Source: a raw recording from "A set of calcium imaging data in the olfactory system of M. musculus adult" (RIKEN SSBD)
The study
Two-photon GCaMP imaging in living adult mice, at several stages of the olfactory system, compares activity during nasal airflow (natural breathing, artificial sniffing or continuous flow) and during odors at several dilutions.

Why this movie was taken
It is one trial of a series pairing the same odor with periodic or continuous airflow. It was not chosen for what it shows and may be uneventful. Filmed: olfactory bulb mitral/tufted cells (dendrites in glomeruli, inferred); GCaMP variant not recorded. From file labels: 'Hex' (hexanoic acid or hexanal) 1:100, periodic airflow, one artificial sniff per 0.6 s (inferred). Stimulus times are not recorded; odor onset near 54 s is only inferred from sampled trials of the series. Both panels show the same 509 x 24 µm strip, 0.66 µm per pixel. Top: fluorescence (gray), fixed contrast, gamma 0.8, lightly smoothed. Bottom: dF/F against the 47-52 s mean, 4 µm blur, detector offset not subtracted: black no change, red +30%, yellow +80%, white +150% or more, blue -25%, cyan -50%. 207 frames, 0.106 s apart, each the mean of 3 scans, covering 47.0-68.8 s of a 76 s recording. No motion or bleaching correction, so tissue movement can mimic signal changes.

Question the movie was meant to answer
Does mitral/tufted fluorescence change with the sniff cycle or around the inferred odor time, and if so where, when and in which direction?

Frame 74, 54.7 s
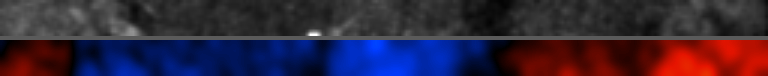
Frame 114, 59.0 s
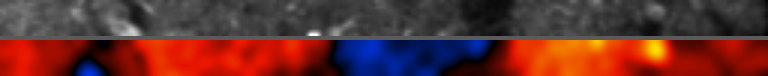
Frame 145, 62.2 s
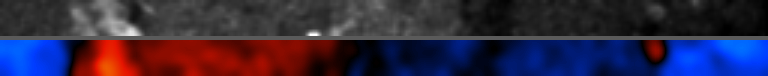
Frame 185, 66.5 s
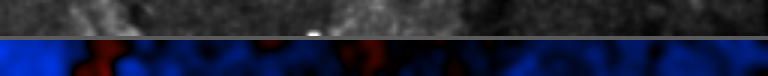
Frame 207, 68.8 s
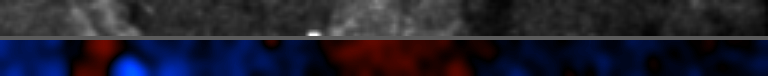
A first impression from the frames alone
Depth of the post-odor undershoot follows earlier airflow coupling, not odor response size. Seen: before odor, both ends and the bounded glomerulus swing about ±20% with each sniff, and the later responder only about ±5%. The odor drives the responder most (about +125 to +150% crests). After about 60.9 s the three airflow-coupled glomeruli fall to about -30% or lower, while the responder falls only to about -10 to -15%. If the undershoot were self-adaptation scaled to odor drive, the responder should be lowest. Inference: the odor may withdraw airflow-driven input, which the 47-52 s baseline already contains, or lateral inhibition may act mainly on these glomeruli. The post-odor floor is somewhat below the earlier sniff trough of about -25%, so losing the pulse may not explain all of it. Only about five regions are compared.

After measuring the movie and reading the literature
After an odor, some glomeruli briefly ignore air puffs
In one strip of mouse olfactory bulb, in both trials with puffed air, about six seconds of odor left two of four measured regions responding to plain air puffs only a quarter to a third as strongly and dimmer than before, while a neighbour that also responded to the odor kept about 60 to 80 percent of its puff response.

What is missing comes first: there is no airflow or odor trace, no imaging of sensory axons, and only one strip, so cause remains inferred.

Mitral/tufted dendrites in several glomeruli brighten with each puff of plain air. The first reader saw that strongly airflow-coupled regions sank below baseline after odor more than the region most driven by odor. That contrast is there in 2 of 2 periodic trials. In the main movie mean raw changes were near end -30%, far end -26%, bounded glomerulus -15%, main responder -11%. Main responder and far end have equal raw baselines, so detector offset cannot create their difference.

The rule drawn from it fails one region of four. The bounded glomerulus has the largest sniff response but a shallow mean dip in 2 of 2 periodic trials. Including it, the rank correlation of dip with sniff amplitude is 0.43 and 0.17. The ordering also fails in 2 of 2 continuous-flow trials, where the main responder dips about as far as both ends and the bounded glomerulus barely beyond noise.

What is seen instead is a change in response to air. Puffs continue after odor, but near and far ends keep only 0.25-0.33 of their earlier amplitude, the main responder 0.44-0.56 with noisy estimates, and the bounded glomerulus 0.62-0.81. Spatial quarters of each region agree. Recovery takes seconds; the near end is still at 0.56-0.60 about six seconds later. The dip tracks amplitude lost, though with four points and partly by arithmetic.

I tested whether losing puffs could push the floor below the old trough. With decay of 0.26 s it could, to within 0.3 units in every region; with 0.15 s it could not in the bounded glomerulus or main responder. Measured decay was 0.25-0.34 s in trial 39. Extra inhibition is thus unnecessary but not excluded.

Adaptation of sensory input shared by odor and airflow is my leading reading. The main responder had little airflow drive to lose, so its shallow dip is no argument against it. Evidence against: the bounded glomerulus declines most within continuous-flow odor yet keeps its air response, while the far end hardly declines and loses much. Lateral inhibition, and the indicator's weaker response at low calcium, remain possible. About 5-6% of far-end pixels reach display black, a minor effect.

The nearest paper I opened reports weaker glomerular odor responses after prolonged odor, ascribed to the periphery. A test with plain airflow was not found, but the probable source paper could not be read.

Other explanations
(a) Lateral or presynaptic inhibition onto N and F, e.g. from late-active L (about 25%). For: L is raised until about 63 s while N and F are lowest; B spared. Against: L adjoins B as well as N; N is still at 0.46-0.55 after L is below its own baseline; F is farthest from L.
(b) GCaMP supralinearity: lower resting calcium, from any cause, gives smaller transients (about 10% as main cause of the amplitude loss). For: the indicator is known to be cooperative. Against: B and F have similar late pulse ratios without similar levels, but this is weak; not separable here.
(c) Residual odor, receptor antagonism or silencing in the nose (about 5%). Nothing direct either way.
(d) Motion, bleaching or offset (about 5%). Against: recovery, repeat in 2 of 2 periodic trials, region-specific pulse change, R-F equal baselines. Offset does inflate N/B versus R.
(e) Weaker airflow after odor. Against: B kept 0.62-0.81. Not excluded: a modest weakening with region-specific thresholds; no flow trace.
(f) Reader's rule, 'follows earlier coupling': works for N, F, R; fails for B (2 of 2 periodic) and in 2 of 2 continuous trials.

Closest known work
NEAREST OPENED: PMC4585128 (passages): 30 s odor cuts later glomerular odor responses to about 60-70%, recovering over minutes, cross-habituating to a related odor; title attributes it to reduced peripheral input. Same: weaker glomerular responses after odor. Left as new: the test stimulus here is plain airflow, about 6 s odor, seconds-scale recovery, one odor-responsive neighbour largely spared.
PMC8059884 (passages): M/T calcium suppression nearly always accompanied by reduced glutamate; authors suggest OSN adaptation, receptor inhibition or external tufted input. Supports loss of drive; its window ends 500 ms after odor and no air-response test was seen.
PMC13116878 (passages): basal glomerular activity is partly airflow-driven and lowered by nostril plug; supplies a baseline to lose. Its long-odor test showed only a small change.
PMC3027679 (passages): airflow alone modulates rat M/T and LFP; no post-odor loss seen.
PMC7378796 (passages): sniff-locking in OSN and M/T; GCaMP6f kinetics.
PMC7335155 (passages): odor antagonism in OSNs; indirect.
Not opened: PMC4299258 (not in open collection); Iwata 2017.

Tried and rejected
Offset as whole cause: rejected for R vs F, but distorts N/B vs R. Pulse stoppage: rejected by B. Extra inhibition required for the low floor: not required by the decay model at tau 0.26-0.34 s to within 0.3 units, but would be for B and R at 0.15 s. Black clipping: 5-6% of F pixels only. Bin regression: supports the reader only without B; correlation with odor crest is near zero or negative in periodic trials with all bins in raw units (-0.28, 0.08), 0.18 and 0.48 with black level as offset, and 0.67-0.93 in continuous trials; bins not independent, so not proof. Fits of offset decay for R, F, B in trial 40 started on a wrong crest and were discarded; phase after odor showed no repeatable shift in N or B. Frames average 3 scans (0.106 s) and the movie is lightly smoothed: both act equally before and after odor and cannot create a region-specific change; no projection was used by me beyond region means. Brightness between movies not compared (black points differ). Further searching was refused at the limit.

